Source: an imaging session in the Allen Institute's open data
# A lull after reward in motor cortex, and one neuron that fires into it

This small patch of motor cortex grew quieter when the mouse got water. For about five seconds after each reward, eleven neurons together gave bursts at half their usual rate, and five of them nearly stopped. One neighbour did the opposite. Its burst rate rose almost fourfold, mostly once the mouse had finished her first run of licks.

None of this was what the experiment asked for. A thirteenth neuron was connected to a motor that brought the water spout to the mouse, and the animal was meant to learn to drive that cell. The cell earned 45 rewards in 16 minutes, yet it showed no lasting increase in activity and no clear timing to the trial. The session therefore shows cells that followed the mouse's drinking more closely than her task. It also suggests why mastery may have been hard: the signal was noisy, and the spout made most of its steps between the bursts that were supposed to move it.

## The circuit and the task

The cells lay 125 micrometres deep in primary motor cortex, near the top of layer 2/3, in a female mouse aged five and a half months. Pyramidal neurons in this layer combine sensory and premotor input, excite one another, and drive the deeper neurons that carry commands out of the cortex. Tying reward to one of them poses a hard problem for the brain. It must work out which of many thousands of cells caused the good outcome, then make that cell fire again.

The mouse carried a red calcium indicator, jRGECO1a, which in such transgenic lines is found mainly in excitatory pyramidal neurons (Dana and colleagues, PLoS One, 2018). She had also been injected with a virus to put a green indicator into noradrenaline axons from the locus coeruleus. The colour of the thirteen signals described here is not recorded, but they came from patches the size of cell bodies and behaved like separate neurons, so they are taken to be cortical cells. They say nothing direct about noradrenaline. The experimenter chose them by hand, and the microscope measured them about 19 times a second.

Each trial began with the spout being pulled back and a tone. When the chosen cell, called the conditioned neuron, brightened past a threshold, the spout stepped towards the mouth about a tenth of a second later. Nine steps within ten seconds won the trial, and the next lick released water. Otherwise the trial timed out without any signal. A new tone followed about 3.4 seconds after a reward, or 2 seconds after a failure.

Three cells held this role within about half an hour. The first had five trials and the second had 22. The third had six trials, then a main run of 83 with adjusted thresholds. Numbers below come from the main run unless stated otherwise. The shorter runs, with 11 rewards between them, serve as a check. How much training the mouse had on earlier days is not recorded.

## Neurons burst rarely and mostly alone

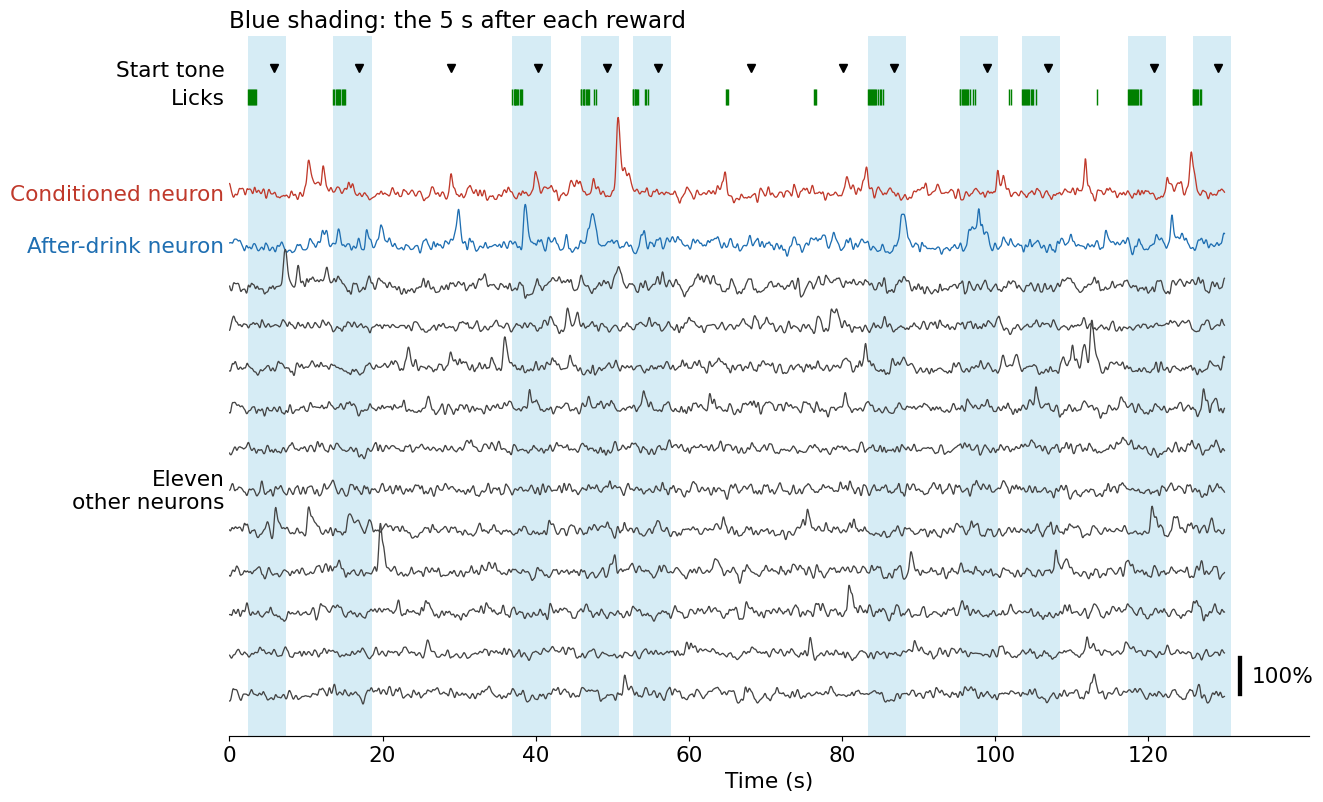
The figure shows all thirteen cells over about two minutes. Each spent most of its time near rest and occasionally gave a sharp flash. A burst here means a flash at least four times the size of the cell's background fluctuation, once averaged over a few images. It probably reflects several closely spaced spikes; single spikes would mostly go unseen.

The cells gave 400 bursts, at rates from 0.8 to 3.1 per cell per minute. A typical burst raised brightness by 59% and fell to half within about 0.2 seconds. Only three downward swings met the same standard, so few bursts are likely to be noise.

Bursts were largely private. Another recorded cell burst within a quarter of a second on 27% of occasions, against 19% expected by chance. That small excess narrowed, to 26% against 21%, when the background shared by all the cells was discounted. These neighbours seem to receive some common drive, but each probably needs its own particular inputs to fire strongly.

Bursting continued between trials. In the pauses after failures and the short stretch after the task ended, 95 seconds in all, the cells gave 1.6 bursts per cell per minute. During trials, away from reward, they gave 2.1, a difference within chance. Burst size was nearly the same, 57% against 59%. But the pauses were brief and nothing announced them to the mouse, so they do not show what the circuit does at rest.

## Part of the circuit goes quiet for five seconds after reward

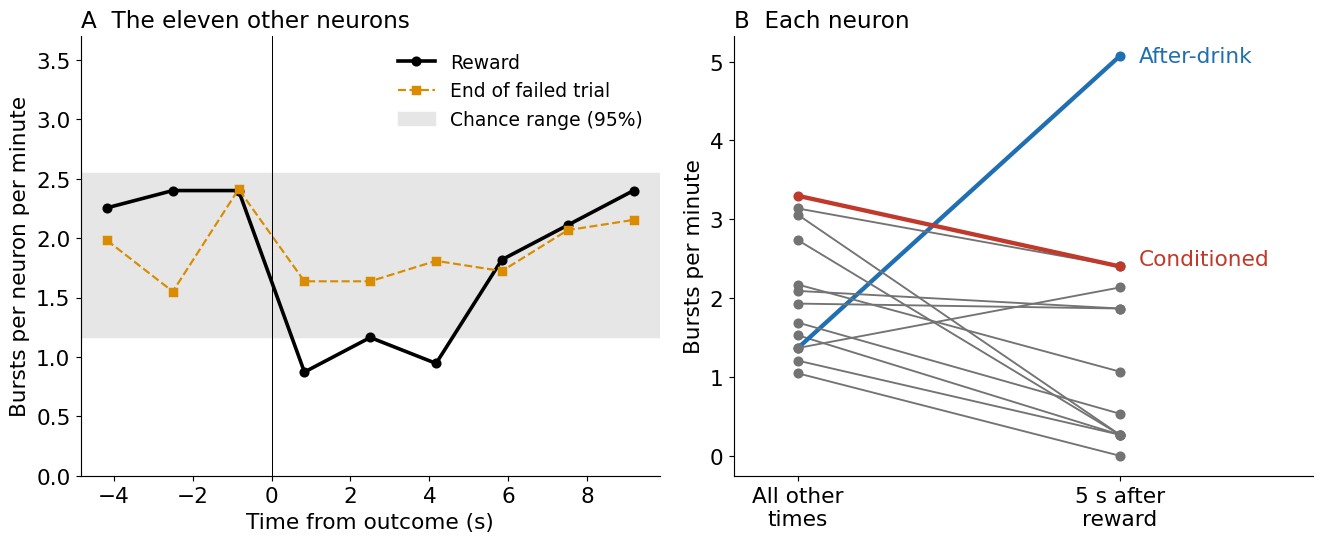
The eleven neurons other than the conditioned cell and its contrary neighbour gave 41 bursts in the five seconds after rewards, where chance predicts 73 (p < 0.001). Their rate fell from 2.0 to 1.0 per cell per minute. Even with all thirteen cells included, the count was low, 69 against 93.

The lull began with drinking and outlasted the first run of licks, which typically took just over a second. Between five and eight seconds after reward, bursting was back to normal. The effect appeared in both halves of the run, with 21 bursts against 36 expected and then 20 against 37. The earlier short runs pointed the same way, with 8 against 17.

Failed trials brought no such lull, although they too were followed by the spout's withdrawal and a new tone. After failures the same cells gave 59 bursts against 61 expected, reliably more per trial than after rewards (p = 0.006).

Nor did the lull fall evenly. Five neurons together gave just 4 bursts where 28 were expected, while four others showed little or no decline. Picking the quietest cells after the fact exaggerates such a contrast, but the division held on fresh trials. Cells identified as strongly suppressed on half of the rewards gave 15 bursts against 39 expected on the other half, while the remaining cells kept about four fifths of their expected number.

Drinking moves the brain, which could hide bursts from the microscope. That does not seem to be the explanation. When the brain shifted the same way at other times, the cells still gave 1.8 bursts a minute each. Artificial bursts added to the recording were recovered about as often after reward as at other times, 81% against 84%. The largest real bursts, which are hardest to miss, also fell by almost half.

The cause is a matter of inference. The simplest guess is that these cells take part in whatever the mouse does while waiting, such as shifting her forelimbs or feeling for the spout, and lose their drive when she settles to drink. Active inhibition is another possibility. Other work shows that reward excites most VIP interneurons across the cortex, including motor areas (Szadai and colleagues, eLife, 2022). Those interneurons chiefly release pyramidal cells from inhibition, so that pathway alone would predict more firing, the opposite of what most of these cells did. This session cannot separate reward itself from swallowing, stillness or a change in arousal. Licks that brought no water were too few to decide: 12 bursts followed them within three seconds, against 15 expected.

## One neuron fires after the first run of licks

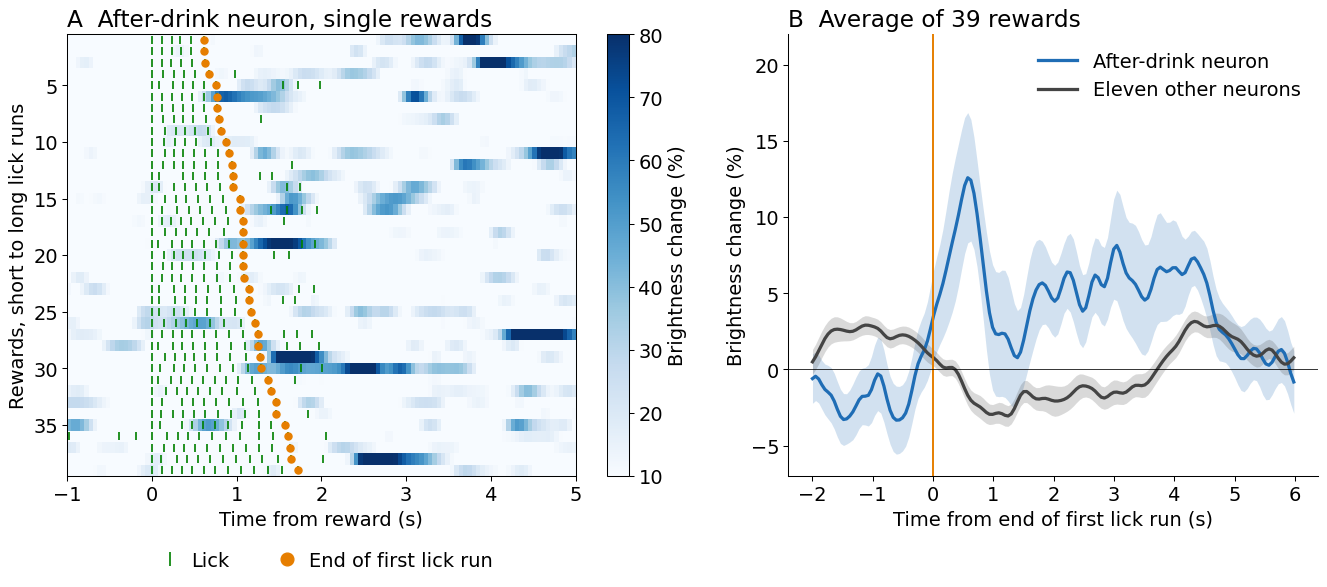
The most unusual cell, here called the after-drink neuron, placed 19 of its 36 bursts in the five seconds after reward, a window that made up only 23% of the run. Its rate rose from 1.4 to 5.1 bursts per minute (p < 0.001). Failed trials brought no such rise.

It was not responding promptly to water. It hardly ever burst in the first second, when licking was fastest. Its activity instead tended to begin after the first unbroken run of licks. Licks could be followed for only about two seconds after reward, but the end of that run was seen on 39 rewards, between 0.6 and 1.7 seconds after the water. The cell's average brightness peaked 0.6 seconds later, about 13% above rest.

Because the lick runs varied in length, their end can be told apart from a fixed delay after reward. Shortly after the true end of each run the cell was 10% above rest. With run lengths swapped between trials, the figure was only 6% (p = 0.002). The cell behaved similarly in the earlier short runs, brightening by 23% after the 11 rewarded lick runs there. Brain movement worked against this signal. The displacement that followed reward should have dimmed this cell by about 4%, yet over the same period it brightened by about 5%.

The cell was not simply marking the end of drinking, however. On 19 of the 39 rewards the mouse licked again, typically after a pause of 0.4 seconds, and the response was no smaller. Clear bursts followed only 15 of the 45 rewards, and half of those bursts came more than a second after the run had ended. Two to four seconds on, the cell still averaged about 6% above rest. Brief dry licks were followed by little or no rise, though they were too few to establish that water is needed.

Since the activity mostly follows the break in licking, it is unlikely to be the command to stop. Cerebellar Purkinje cells, by contrast, have been shown to change their firing hundreds of milliseconds before a lick bout ends (Gaffield and colleagues, eLife, 2022). A plausible guess is that this cortical cell belongs to the actions that come next, such as swallowing, wiping the mouth or resetting posture. It might also rebound when inhibition tied to licking is lifted.

This same cell had been the conditioned neuron for the earlier 22 trials, and won only three. It is tempting to blame its habit of firing after reward, which is useless for earning one. But the spout was harder to drive in that run. Replayed through a simulation of those settings, each of the other twelve cells also lost most trials, so its preference need not be the reason.

## The lull carries into the next trial without changing its result

The next tone arrived before the lull had ended, so the circuit tended to begin a trial more quietly after a win. In the first two seconds after the tone, the eleven neurons together gave 0.40 bursts per trial following a reward and 0.68 following a failure (p = 0.05).

The tone itself did little. No single cell responded reliably to it. After failures, the twelve neighbours of the conditioned cell brightened together by about 2%, which could be a weak alerting response or a small movement. After rewards even this was absent.

The carry-over had no detectable effect on success. The conditioned neuron won 58% of trials that followed a win and 51% of those that followed a failure, well within chance. Its own bursting was not reliably reduced by reward either, with 9 bursts against about 12 expected. What looks like a memory of the previous outcome is most simply explained as the tail of the lull, overlapping a trial that starts soon afterwards.

## The conditioned neuron won rewards without taking control

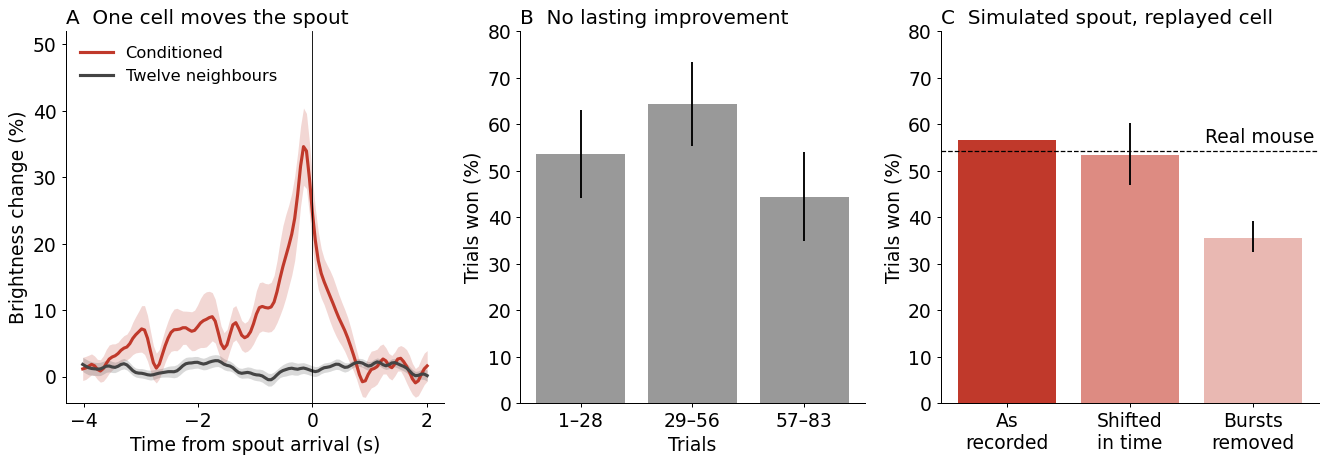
In the last second before the spout arrived, the conditioned neuron was on average 19% above rest, while its twelve neighbours averaged under 1%. This looks like finely targeted control, but the apparatus guarantees it. The spout arrives because that cell has just brightened, so even a randomly active cell would show such a peak. The neighbours were not wholly independent, though: 16 of the cell's 50 bursts coincided with one of theirs, against about 9 by chance.

A cell under learned control should become more active, or concentrate its activity in the period when it counts. This one showed neither change. It burst about three times a minute both while the spout could be won and at other times. Its overall rate, 3.1 per minute, matched the 3.2 it had shown earlier, when another cell drove the spout and the laser was set brighter. Across successive thirds of the run it gave 17, 21 and 12 bursts and won 54%, 64% and 44% of trials. Wins took a median of 6.7 seconds and did not get faster.

A simulated spout, driven by the cell's recorded brightness, reproduced the real outcome on 75 of 83 trials and won 57% overall. When the recording was slid to random times relative to the tones, it still won 53%, a gap too small to establish any timing. The cell's activity was worth about as much whenever the trial happened to start.

There was a hint of early progress, from 9 wins in the first 20 trials to 14 in the next 20. That rise is within chance, was probably helped by a slow drift of the cell's resting brightness towards the threshold, and did not last. Motivation may have been fading, because licks per reward fell from about 13 over the first ten rewards to 7 over the last ten. The final six trials all failed.

Mice can learn this task quickly. A larger study of the same task, using a green indicator, found that success rose and the conditioned neuron's activity roughly doubled within 40 trials, with little change in most surrounding cells (Daie and colleagues, bioRxiv preprint, 2026). This cell, on this day, did not follow that course.

## The spout mostly moved between the cell's bursts

Bursts did matter. The conditioned neuron won 27 of the 32 trials in which it burst, against 18 of the 51 in which it did not. Those 18 wins, 40% of all rewards, do not mean that the cell was silent. Most contained a smaller flash, three to four times the background fluctuation and more often real than noise. Fewer than one win in five had neither.

Even so, the spout mostly crept. Only 24% of its steps fell in or just after a burst, or 36% counting the smaller flashes, and only about a third of a winning approach took place in its final second. In the larger study, most of the movement came in the last second before reward.

The likely reason is how noisy the signal was. The threshold sat 34% above the cell's resting brightness, while the measurement flickered by about 22% from one image to the next. The signal was over threshold in about one image in ten, and the spout edged forward on these brief excursions. With every clear burst replaced by ordinary background, the simulated spout still won 36% of trials. Some of that background is probably real spiking too small to resolve, and some is noise in counting photons. The shares cannot be fixed: simulations with no structure in time won anywhere from 13% to 52%, depending on the noise assumed.

This suggests an explanation for the lack of learning, though one session cannot test it. In common theories of reward learning, recent activity leaves a brief mark on a cell's synapses, and a reward signal strengthens whatever is marked. Such a rule works best when reward follows closely on firing. Here bursts did predict wins, but only 17 of the 45 rewards came within two seconds of one, or 26 counting the smaller flashes. The synapses that could have made the cell fire on cue may have received a diluted lesson.

## Licking also brings small signals that may not be firing

At the first rewarded lick, three or four of the twelve neighbours abruptly brightened and about as many dimmed, by amounts ranging from a 9% fall to a 14% rise. Much the same pattern accompanied dry licks (a correlation of 0.78 across cells). It would be easy to read this as one group excited by licking and another inhibited.

Tissue movement is a serious rival. The brain shifted sideways by about a micrometre during drinking, and the cells that brightened were not giving extra bursts. Yet that shift, if anything, predicted the reverse pattern across cells. It was measured only once a second, so the source could be either a quicker jolt or a small real change in firing.

Movement accounts better for a later change. From 1.5 to 4 seconds after reward, the eleven neurons of the lull dimmed by about 3% on average. Their sensitivity to movement at other times predicted about half of that dimming and, less certainly, which cells would dim most (a correlation of about 0.5). Real changes in firing, or in the surrounding mesh of axons and dendrites, may make up the rest. The evidence for the lull therefore rests on the missing bursts rather than on the dimming.

## What the session leaves us with

In these thirteen hand-picked cells of one mouse, the clearest organising event was the reward and the drinking that came with it. Some neurons nearly stopped bursting for about five seconds, others carried on, and one became active once the first run of licks was over. The tone, which announced the chance to act, barely registered. A circuit that had learned the task might be expected to carry activity forward from that tone to the conditioned neuron. These cells changed when the mouse drank, but showed no sign of preparing to earn the water.

